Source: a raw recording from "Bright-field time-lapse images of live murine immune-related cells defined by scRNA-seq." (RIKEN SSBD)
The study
Single live mouse cells were filmed in bright field, then isolated with an automated cell picker and profiled by single-cell RNA sequencing, which gave each cell its type. One set covers three cell lines (T cell, leukemia, hematopoietic progenitor), apparently imaged as a mixture (inferred from the file name); another covers primary blood CD4+ T, CD8+ T and B cells.

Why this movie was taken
It is one recording of many, made to pair the label-free appearance of a cell over time with its sequenced type. This cell was assigned to the T cell line. Greyscale transmitted light, Nikon Ti2-E inverted microscope, 20x objective, one focal plane; no fluorescent marker, and brightness is optical contrast that depends on focus. 30 frames, 1 min apart, 0 to 29 min. The field is a 32 x 32 µm crop, enlarged 4x (bicubic) from 100 x 100 pixels to 0.08 µm per pixel, so fine detail is limited; contrast is fixed. The crop appears to be re-centred on the cell in each frame (inferred), so travel across the dish cannot be read. No treatment or control is recorded; medium, temperature and substrate are unknown. The movie was not chosen for any event and may be uneventful.

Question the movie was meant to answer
What do the shape, outline and internal texture of this cell look like over 29 min, and do they change?

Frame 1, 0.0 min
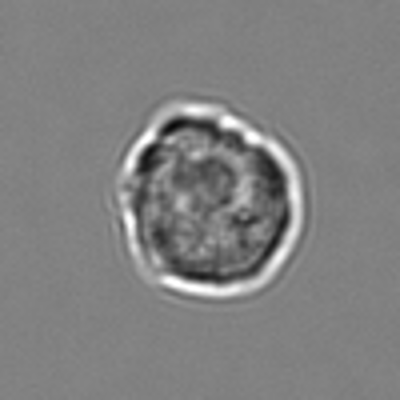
This is a single cultured mouse T-line cell, a rounded lymphoid cell built around a large nucleus, with a comparatively thin layer of cytoplasm carrying mitochondria, vesicles and granules. Beneath its plasma membrane lies an actomyosin cortex, whose tension pulls the cell toward a sphere; in other lymphocytes, local cortical weakening or actin assembly pushes out blebs, ruffles or a leading edge within seconds to minutes. One frame per minute can therefore show lasting changes of shape but will miss the quickest protrusions. With no stimulus recorded, the movie probes baseline behaviour: how stable the outline and interior of a cell of known transcriptional type are.

At the start the cell is rounded and unpolarised, about 15 µm across to the outside of its refracting rim (13 µm to the inside), large for a resting lymphocyte but plausible for a growing line. Its continuous, sharply refracting edge suggests an intact membrane. The cortex is not perfectly smooth: shallow lobes separated by small notches along one side, and a small irregularity on the adjacent flank, probably mark low blebs or ruffles. The interior is granular, with a rounded, darker area off centre that could be part of the nucleus or a nucleolus, though a single focal plane cannot settle this. No cleavage furrow, uropod or apoptotic fragmentation is visible.

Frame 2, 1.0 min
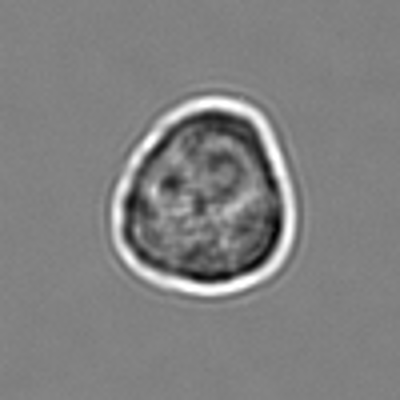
Within one minute the cell has remodelled its surface: the shallow lobes and notches are gone, and a smooth, continuous edge now encloses a blunt pear shape that narrows at one end, with flattened flanks leading to it. Loss of the lobes this fast fits low blebs or ruffles, which in other cells are retracted in tens of seconds to a couple of minutes as actin and myosin reassemble under the membrane. The overall dimensions barely change, so the cortex has probably redistributed the contents rather than altered cell volume. Uneven cortical tension, or weak early polarisation, could produce the taper; a rounded cell rolling to show another profile could also contribute.

Inside, the coarse granules lie mostly in the broad half, while the narrower half holds smoother material with an arc-shaped dark structure and a compact dark spot. The smoother region may be nucleus with nucleoli, but rotation or a focus shift prevents matching these to the earlier dark area.

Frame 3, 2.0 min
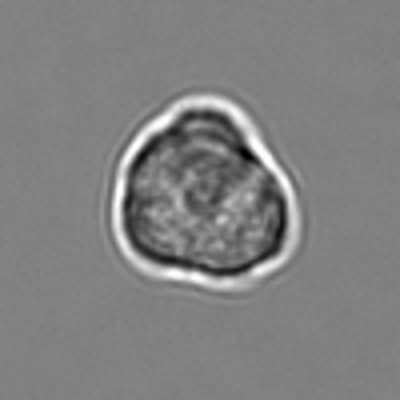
The cell has turned its tapered end into a distinct rounded cap, about 6 µm wide and standing roughly 2 µm above the body, with an indented shoulder on each side. The cell is no longer than a minute ago, so the flanks probably drew inward as much as the tip pushed out, as expected if the cortex contracts around a weaker patch. This favours uneven cortical tension as the cause of the earlier taper, although rolling could have brought an existing bulge into profile.

The cap looks smooth and granule-poor, as a broad bleb or blunt pseudopod would, since organelles usually lag behind new protrusions. Curved bands cross its base. They could be the old cortex left behind as membrane detached, or the nuclear margin, but edge fringes could mimic both.

The cell's opposite side has become slightly wavy, so remodelling is not confined to the cap. The dark spot and arc inside can no longer be matched with confidence, consistent with movement of the contents, rotation or a focus shift.

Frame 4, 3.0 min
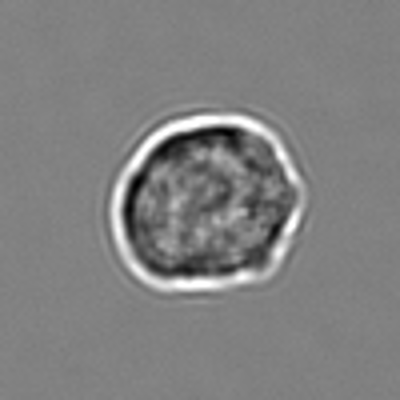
The cell has withdrawn its rounded cap within a minute and pushed out a smaller, blunt point about a quarter of the way round its edge. Where the cap stood, the membrane is now a smooth arc. The cell is roughly 1 µm shorter along the old cap axis and slightly wider across it, so its contents were probably redistributed with little volume change. Rebuilding of a contractile cortex under the cap, with yielding or actin assembly at a new site, would explain this. Rolling could have carried the cap round, but the new projection is narrower and granular texture reaches close to its tip, so rolling alone fits poorly.

The flanks beside the point are flattened and end in a second corner, while the opposite side stays evenly curved. This hints at one more active side, though not yet stable polarity. The curved bands vanished with the cap, which weakens the nuclear-margin reading; the nucleus still cannot be outlined.

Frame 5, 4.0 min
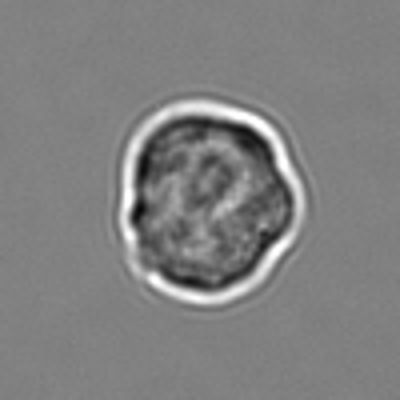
The cell has broadened its narrow point into a smooth, rounded bulge about 6-7 µm wide, while the second corner beside it has been absorbed into an even curve. The point was therefore not simply retracted like the earlier cap. Pressure spreading the membrane over a yielding cortex, or actin assembly along a wider front, could explain this. The cell has also lengthened by roughly 2 µm across the bulge's axis and narrowed by nearly 1 µm along it, so its whole cortex has probably been reshaped, though rolling may contribute.

On the formerly smooth opposite flank, the membrane now has a small indentation and, next to it, a low lobe with a fainter edge, plausibly a new shallow bleb. This activity on both sides weakens the earlier hint of a single active side and suggests shifting instability rather than stable polarity.

A dark, incomplete ring, 3-4 µm across, lies near the earlier central hook-shaped feature. It could be nuclear, perhaps nucleolar, but focus or rotation may have revealed it.

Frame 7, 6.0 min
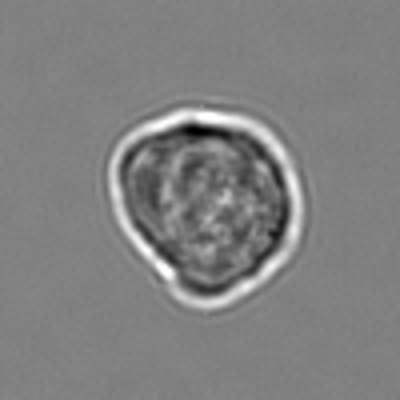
The cell continues to swap one broad protrusion for another. In the first minute the bulge spread wider, with a sharper notch on one shoulder, while the indentation and low lobe on the opposite flank largely smoothed out, as expected of a shallow bleb being retracted. By 6 min the cell had absorbed the bulge into an even curve, pushed out a small rounded cap about 6 µm wide and a blunt shoulder elsewhere, and flattened the flank between them. Overall size changed little, so cortical contraction in one region has probably driven cytoplasm toward weaker ones, though rolling could contribute.

A pale curved band again crosses the cap's base. Its return with a second cap modestly supports old cortex left beneath a bleb, but an edge fringe remains possible.

A pale arch around the central darker area is recognisable throughout, so this may be a real structure, perhaps the nuclear margin. Outside it, the new shoulder holds smoother, granule-poor material.

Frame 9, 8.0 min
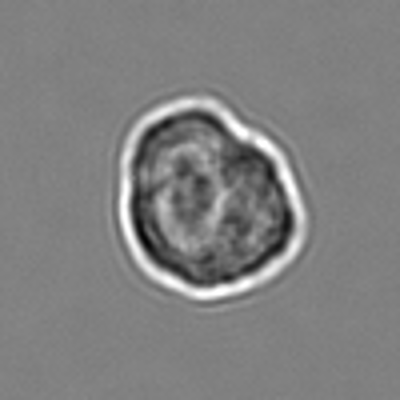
The cell retracts one bleb and pushes out a broader lobe on nearly the opposite side. At 7 min the body has rounded up, its profile about a tenth smaller than at 6 min, probably because a rounder cell stands taller out of the plane. The cap has shrunk to about 5 µm wide, with a faint, thin edge, almost no granules and a dark boundary across its base. This look strengthens the bleb reading and fits a cortex persisting or re-forming beneath it, though edge fringes may contribute to the boundary. By 8 min the cap is absorbed, leaving only a blunt contour, consistent with actomyosin drawing the membrane back in, and the profile has regained its area.

The new lobe is set off by a notch on one flank. Cortical contraction has probably driven cytoplasm toward this weaker side, with rolling possibly contributing. The notch lacks a clear partner opposite, so it gives no good evidence of a division furrow.

The pale arch persists at 7 min, and a pale oval about 6 by 9 µm encloses several dark spots at 8 min. Probably this is nucleus with nucleoli or chromocentres, while the granular cytoplasm lies mainly to one side; rotation or focus may have exposed it.

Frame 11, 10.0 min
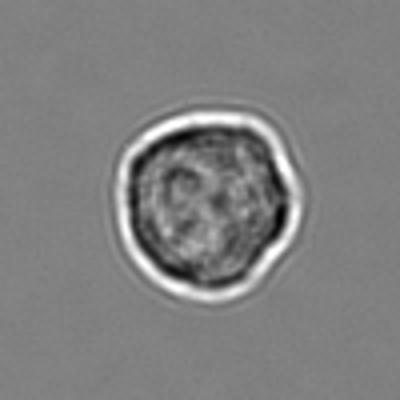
The cell gathers a broad part of its surface into a cap and then absorbs it, again reversing a protrusion within about a minute. At 9 min a second notch opposes the earlier one, enclosing a low cap about 10 µm wide; by 10 min both notches and the cap are gone and the outline is rounder. Cortical contraction around a weaker region, followed by its reinforcement, would explain this. The quick loss of the paired notches argues against a division furrow. Texture reaches into this cap, unlike the clear cap at 7 min, so a deformation carrying cytoplasm fits better than a newly detached bleb. A shallow indentation now borders a blunt bulge on another flank.

The pale oval remains in much the same place at 9 min, and a dark arc within it persists at 10 min as its border fades. This supports a nuclear region with internal structure, and makes rolling alone a poor explanation for the outline changes. The fading may be only a focus shift.

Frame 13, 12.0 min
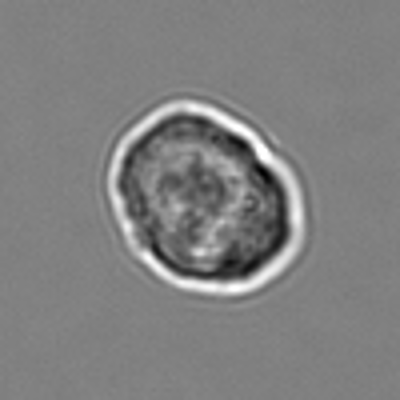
The cell first draws its surface smooth and then deforms it somewhere else, so the cortical instability continues. By 11 min it has absorbed the bulge and its neighbouring indentation into an oval about 14 by 16 µm. One flank has a thinner, fainter edge with a dark line just inside, plausibly a shallow bleb over older cortex, though a tilted edge could look similar. By 12 min the long axis has swung by about 60° to lie obliquely. A sharp notch now marks off a broad, granular lobe, and a weaker kink lies on the opposite flank. Local contraction squeezing cytoplasm toward the yielding end would explain this. Simple turning of the whole cell fits less well, because the pale-rimmed area inside shifts by about 1 µm in the opposite sense to the swing.

The unequal indentations resemble the pair at 9 min, which vanished within a minute, so they are weak evidence for a division furrow.

A pale margin around dark spots is clear at 11 min and partly visible at 12 min, supporting the nuclear reading. The spots have changed arrangement, from rotation, focus or real movement. Beside them in the lobe, a tiny ring could be a vesicle.

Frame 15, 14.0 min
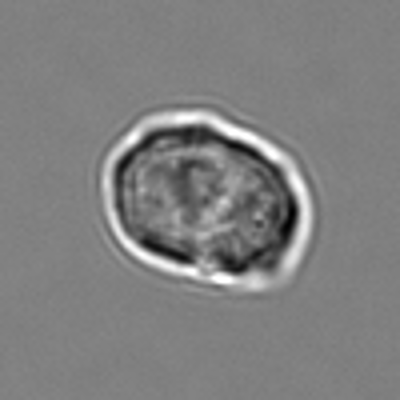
The cell stretches into its most elongated shape so far and puts out a new bleb-like protrusion where the broad lobe was. It measures about 17 by 14 µm at 13 min and nearly 18 by 13 µm at 14 min, along almost the same axis, so this stretch outlasts one minute. Contraction around the waist, squeezing cytoplasm toward both ends, would explain it. The sharp notch has smoothed away by 13 min, again arguing against a division furrow.

At 13 min a small, granule-poor corner stands about 2 µm beyond a continuous dark curve across its base. A pale wedge separates that curve from the outer membrane, good support for membrane lifted off older cortex, though edge optics may exaggerate it. By 14 min a corner remains slightly further round the edge with a hazier rim, so the bleb may be spreading sideways, tilting out of focus or being replaced by a neighbour. A low lobe at the opposite end, also with a dark inner line, is absorbed. A small bright break in the lower edge at 14 min could be a tiny bleb or a surface vesicle.

The pale arch around the dark centre persists, so the nuclear region probably stays put while the cortex remodels. A tiny bright-and-dark body, probably the ring seen at 12 min, remains in the cytoplasm at the bleb's end, shifting by 1-1.5 µm per minute, as a vesicle or lipid droplet might.

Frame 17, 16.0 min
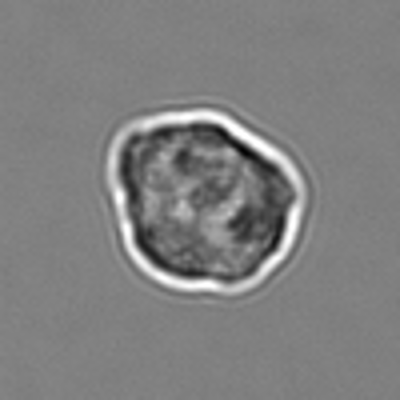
The cell pulls in its bleb-like corner while staying stretched along the same axis, and only then reshapes its cortex into several flattened facets, so no protrusion site has yet become a stable front. By 15 min the hazy corner, its dark base line and the bright break beside it have gone, leaving an elongate oval about 14 by 17 µm with a small notched shoulder on one flank. This fits cortex rebuilding under a bleb, although tilting out of focus could have hidden the last of it. By 16 min the cell is slightly shorter along its old long axis and about 1 µm wider across it. Blunt corners and shallow dents now mark several flanks, probably because many cortical patches are contracting against the cell's internal pressure, with rolling as a possible contributor.

Inside, a rounded dark body about 3 by 4 µm stands out within the pale region at 15 min and is blurrier at 16 min. It resembles the ring at 4 min and may be a nucleolus. A pale band separates it from a darker granular patch, probably cytoplasm, which becomes more compact by 16 min.

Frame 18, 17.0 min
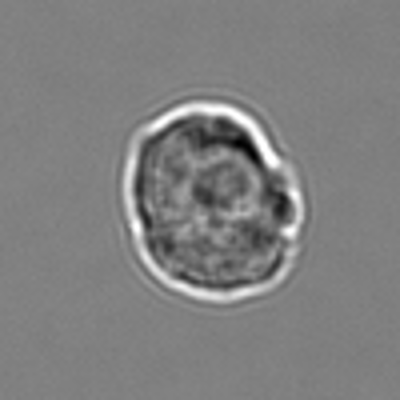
The cell has eased most of its facets back into a smoother contour and concentrated the deformation in one small lobe, about 6 µm wide and 1-2 µm high, near the blunt corner seen a minute ago. Sharp breaks in the refracting edge mark both its sides, so the membrane probably bulges through a local gap in the cortex. Its dark interior differs from the clear cap at 7 min, so it may hold cytoplasm, or be a fold or bleb tilted toward the objective. The cell is about 1 µm longer along this flank and 1 µm narrower across it, again suggesting redistribution with little volume change.

Beside the lobe, a thick dark crescent now lies beneath a low, rounded part of the edge, plausibly older cortex under a broad bleb, or cytoplasm squeezed against the nucleus. Just inside it, a pale rim surrounds a rounded darker area with a compact spot, probably nuclear material, while granular cytoplasm fills the opposite half. Rolling or refocusing could have exposed this arrangement.

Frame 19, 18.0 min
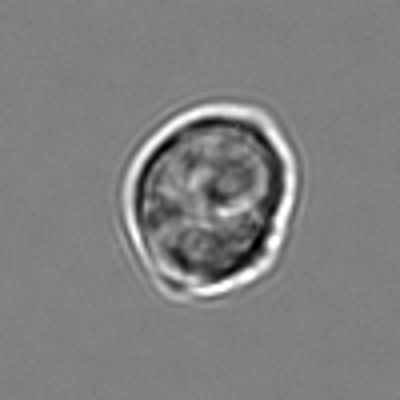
The cell retracts the small lobe and lifts a new bleb elsewhere, again moving its weak cortical site within a minute. The old lobe is now a shallow dent with a bright knot in the edge, consistent with rebuilt actomyosin pulling the membrane in and leaving a fold. About a quarter of the way round, a thin, faint membrane stands roughly 1 µm outside a continuous bright line, with a narrow dark wedge between them. This fits membrane peeling off older cortex at an early stage, though a tilted edge could look similar.

Inside, the pale-rimmed rounded area keeps its place, with the compact spot still on the same side. This supports a real structure, probably nuclear, and argues against much rolling. A small, faint ring now visible in the granular half could be a vesicle or organelle.

The dark crescent noted at 17 min is now part of a band under most of the edge, so focus or edge curvature explains it better than a broad bleb.

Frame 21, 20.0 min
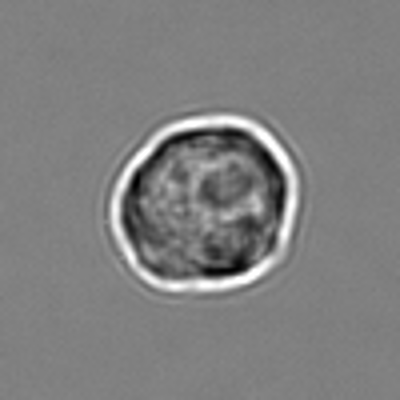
The cell flattens its early bleb and then reseals that flank under a continuous edge, another protrusion reversed within two minutes. At 19 min a thin, faint membrane still runs outside the brighter inner line, but the flank has become straight to slightly dented, with a bright knot where the two meet. This fits actomyosin re-forming under the bleb and drawing the membrane in, leaving a fold. By 20 min the double line and knot are gone, and the same flank bulges as a broad, blunt shoulder.

Most of the shape change comes in the second minute: the cell shortens by about 1 µm and widens by a similar amount, so its volume probably changes little. Fine granules fill the widened side, suggesting that cytoplasm moved there, though rolling or refocusing may contribute.

The pale-rimmed dark area stays in place, supporting a stable nuclear region with perhaps a nucleolus. The small ring from 18 min is not recovered, which weakens the vesicle reading.

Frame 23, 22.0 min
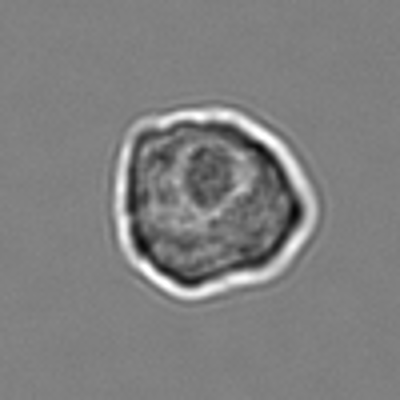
The cell rounds up and then deforms sharply, so cortical remodelling continues without a lasting front. At 21 min the broad shoulder has eased into a nearly circular contour about 15 µm across, with only a low cap and a slight kink at its side. By 22 min the cell has several corners: a blunt point on one flank, another at the base, and a faint-edged corner beside a small notch. The flanks between them are straight or dented, so cortical contraction has probably pushed cytoplasm toward several yielding sites at once. The faint corner could be a shallow bleb, though edge tilt could mimic it. The profile grows by about a tenth as the corners form, more plausibly from some flattening than from added volume.

The pale-rimmed dark area persists but becomes a clearer oval, about 4 by 5 µm, with a V-shaped lower border, and its centre moves about 1 µm sideways toward the cell's midline. That size is large for a nucleolus but small for this cell's whole nucleus, so the nucleolus reading weakens; a nuclear lobe or partial optical section is also possible. Its elongation may be real deformation, rotation or a focus shift.

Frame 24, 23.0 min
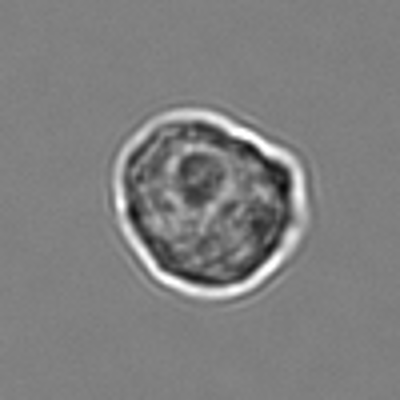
The cell relaxes most of its sharp corners within a minute but keeps one flank under local contraction. The basal point has become a smooth arc, and the faint-edged corner with its notch has merged into an even curve, as expected if cortical tension evens out and pressure rounds the membrane. The blunt side point has also gone. A shoulder now stands further along that side, next to a newly dented flank that was straight, so the cortex has probably tightened there and pushed cytoplasm into the shoulder. The profile shrinks by about 7%, undoing most of the previous minute's spread, which fits the cell flattening and recovering rather than changing volume. The edge is fainter near the old point, perhaps a shallow bleb or a tilted membrane.

A thin pale line runs about 1 µm inside the edge where the faint corner was. It could be older cortex under lifted membrane, but a fringe is possible.

The pale-rimmed dark area stays within 1 µm of its place but is rounder, about 4 µm across. The rounding makes lasting elongation unlikely, although sharper texture elsewhere suggests refocusing contributed.

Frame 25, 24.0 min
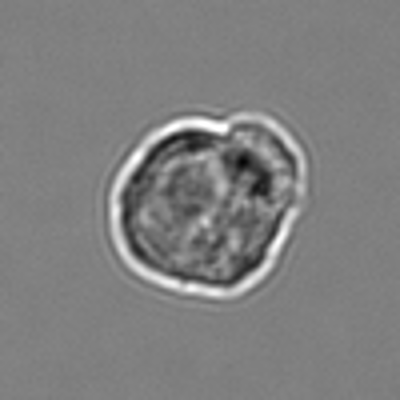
The cell has inflated one of its clearest blebs so far, on the flank that was dented a minute ago and across the neighbouring shoulder. The new lobe is about 9 µm wide and rises roughly 3 µm above a line joining its two notched shoulders, far larger than the roughly 3 µm blebs of Arp3-depleted mouse T cells [PMC7028084]. Its thin, faint edge breaks sharply from the brighter body edge, as expected if membrane tore away from the cortex, or the cortex ruptured there. In Dictyostelium, blebs start preferentially from concave stretches, where membrane tension helps peel membrane off cortex [PMC5532237], so the earlier dent may have favoured this site.

A thick, broken dark arc crosses the base, with paler, finely textured material outside it. It could be old cortex left behind, or organelles crowded at the neck. The adjoining flank has straightened down to a basal corner, probably contracting and helping to push cytoplasm into the lobe.

The pale-rimmed area stays in the main body but has lower contrast, perhaps from refocusing; the lobe therefore seems to contain cytoplasm rather than this presumed nuclear structure, which argues against a division furrow.

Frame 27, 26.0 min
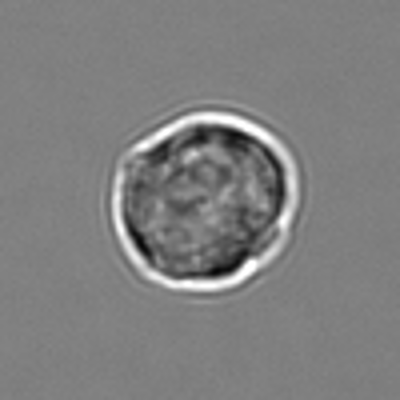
The cell takes back its clearest bleb within a minute, then opens a much smaller one elsewhere. By 25 min both notches and the thin edge are gone, and a thick, continuous edge encloses a blunt corner where the bleb stood. Actomyosin reassembling under the membrane would explain this, with straight flanks beside the corner suggesting tension there. The dark arc at the old base has also gone, as expected if old cortex was dismantled or crowded organelles dispersed, though refocusing could hide it. By 26 min the corner has relaxed into a smooth arc: the cell is about 2 µm shorter on that side-to-base axis without becoming wider, and its profile is a tenth smaller, so its contents have probably shifted in depth.

On a neighbouring flank, a thin membrane about 4 µm wide now bulges roughly 1 µm beyond a fine inner line, between bright breaks in the edge. This fits an early bleb over residual cortex. A faint-edged corner nearly opposite may be another weak site.

The presumed nuclear region now shows a pale-centred dark ring, about 3-4 µm across, rather than a uniformly dark area. Refocusing or rotation probably contributes, so its identity remains unresolved.

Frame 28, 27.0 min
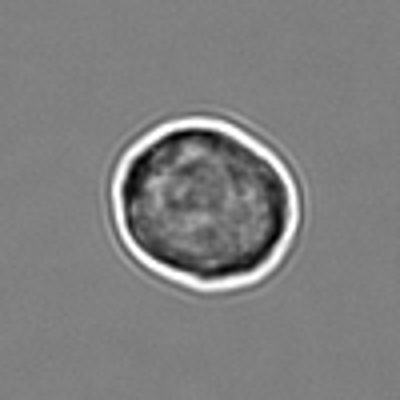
The cell has closed its small bleb within a minute, and the faint corner nearly opposite has rounded off, so both weak sites were short-lived. Where the thin membrane and inner line stood, one thick, continuous edge now follows a blunt, slightly angular contour, as expected if actomyosin re-formed under the bleb and drew it back against the body. The edge is thicker around the whole cell and the interior softer, so a focus shift probably contributes and could hide a remnant of the bleb.

Contraction has not evened out completely: a neighbouring flank has flattened into a very shallow dent, and a blunt point has appeared at the base. Overall size barely changes, again fitting redistribution of contents.

The presumed nuclear region is now only faintly recognisable, in the same half as before: its pale-centred ring has given way to a greyer area, about 4-5 µm across, with a broken dark margin. The ring was therefore probably one optical section rather than a lasting change in that structure.

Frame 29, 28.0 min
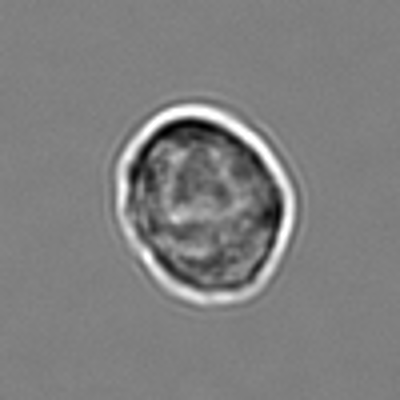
The cell changes from a slightly oval shape to a longer oval lying across its old long axis, and probably starts another shallow bleb on one flank. It lengthens by about 2 µm toward the base and the opposite end while narrowing by nearly 1 µm across. Contraction of the long flanks, pushing cytoplasm toward both ends, would explain this. Turning of the earlier oval could account for part of it, but the new long axis exceeds the old one by about 1 µm and the presumed nuclear region has not swung round with it. The slightly larger profile could come from flattening rather than added volume. The basal point has spread into a broad, blunt end, and the shallow dent has straightened.

On one flank, the membrane is thin and faint over roughly 6 µm, with pale streaks and a broken dark line just inside and a bright knot at its basal end. This fits membrane lifting off older cortex, although a tilted edge could look similar.

The presumed nuclear region stays in the same half, now a dark arch about 4-5 µm wide inside a pale margin. The sharper interior suggests refocusing, so its new shape need not be real deformation. Granular cytoplasm fills the basal half.

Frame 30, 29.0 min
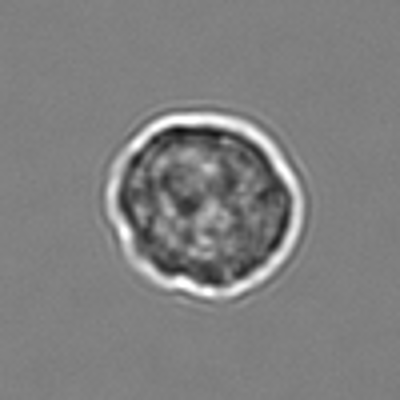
The cell reverses its stretch within a minute, shortening by about 1 µm and widening by about 1.5 µm, as expected if cortical tension relaxes along the flanks and cytoplasm flows back sideways. The flank with the lifting membrane now bulges under a thicker, continuous edge without its pale streaks, consistent with actomyosin re-forming under a shallow bleb, though refocusing could hide a remnant. Bright notches now bound a low lobe about 6 µm wide between that flank and the base, and a blunt corner stands nearly opposite, so the cortex is already yielding elsewhere.

The presumed nuclear region stays in the same half, now mottled with a compact dark spot about 1.5 µm across, possibly a nucleolus or chromocentre; its identity remains unresolved.

Over 29 min, this T-line cell keeps roughly its size and an apparently intact edge while repeatedly deforming. It forms neither a lasting front nor a division furrow, which fits shifting cortical instability. Some turning may contribute, though the pale-rimmed area stays in one half of the cell throughout, which argues against tumbling; the trigger is unknown.

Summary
This T-line cell behaves like a pressurised body held by a contractile actomyosin cortex. Where the cortex weakens or detaches, cytoplasm probably pushes the membrane out, and rebuilt cortex then draws it back. The molecules are unlabelled, so this mechanism is inferred from known bleb biology. In Arp3-depleted mouse T cells, blebs expand in about 19 s and retract in about 32 s, while control cells showed none [PMC7028084]; one frame per minute would catch only single moments of such blebs.

The cell starts rounded with shallow lobes (0 min), smooths to a pear shape (1 min), raises a cap (2 min) and replaces it with a point elsewhere (3 min). Further caps and lobes come and go at 6-10 min. From 13 to 15 min it stays stretched along nearly one axis, most strongly at 14 min (about 18 by 13 µm), with a bleb-like corner at 13-14 min. The cell becomes faceted at 16 min, lifts a shallow bleb at 18-19 min, and turns angular at 22 min. Its clearest bleb, about 9 µm wide, appears at 24 min and is gone at 25 min. A brief stretch at 28 min has reversed by 29 min. The projected area stays within about 10% of its mean and the edge seems intact, with no lasting front, division or fragmentation.

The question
The cell is a rounded to blunt-cornered body, on average 14-16 µm across to the outside of its rim, with a continuous refracting edge and a granular interior. Its outline changes every minute, yet it stays broadly round and, apart from the stretch at 13-15 min, little elongated: 0 and 29 min look alike, while 2, 14, 16, 22 and 24 min show strong deformation. Its interior changes too, but a pale-rimmed darker area lies in the same half of the cell throughout (clearest at 9, 15 and 23 min, faint at 25-27 min).

The movie answers clearly for shape and outline, but only partly for texture, because focus shifts and rotation can mimic internal change. This activity does not mark the T line: of two other free-lying cells of the line, one remodels somewhat less and one stays nearly round and still, whereas a progenitor-line cell is about as active and a leukemia-line cell more so.

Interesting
1. An inner line lies beneath thin, bulging membrane at 13, 18-19 and 26 min, and a dark arc crosses the large lobe's base at 24 min. These could be old cortex left under blebs, as the actin scar seen in Dictyostelium [PMC5532237]. Moderately sure; edge optics can look similar. Test with labelled F-actin, myosin and membrane at one frame per second, and with myosin inhibition.

2. Whole-cell stretch can outlast local bumps. Most caps and notches vanish within a minute, but the stretch at 13-15 min keeps its axis, and over the movie elongation is correlated from one minute to the next (about 0.4) and no longer by three minutes. This could be weak, transient polarity or a slowly relaxing cortex. Low confidence: one clear episode in one cell. Test with faster, longer imaging of many cells, alongside myosin or RhoA reporters.

3. The pale-rimmed area, about 4-5 µm across, stays in one half but swings sideways by about 3 µm: to one side at 7-11 min, to the other at 16-21 min, and back by 24 min. The nucleus or whole cell may turn slowly in the plane, without tumbling. It may be a nuclear lobe, a nucleolus or an optical section of the nucleus. Fairly sure it is a real structure, unsure of its identity. Test with a live DNA dye, a nucleolar marker and z-stacks, which would also measure rolling.

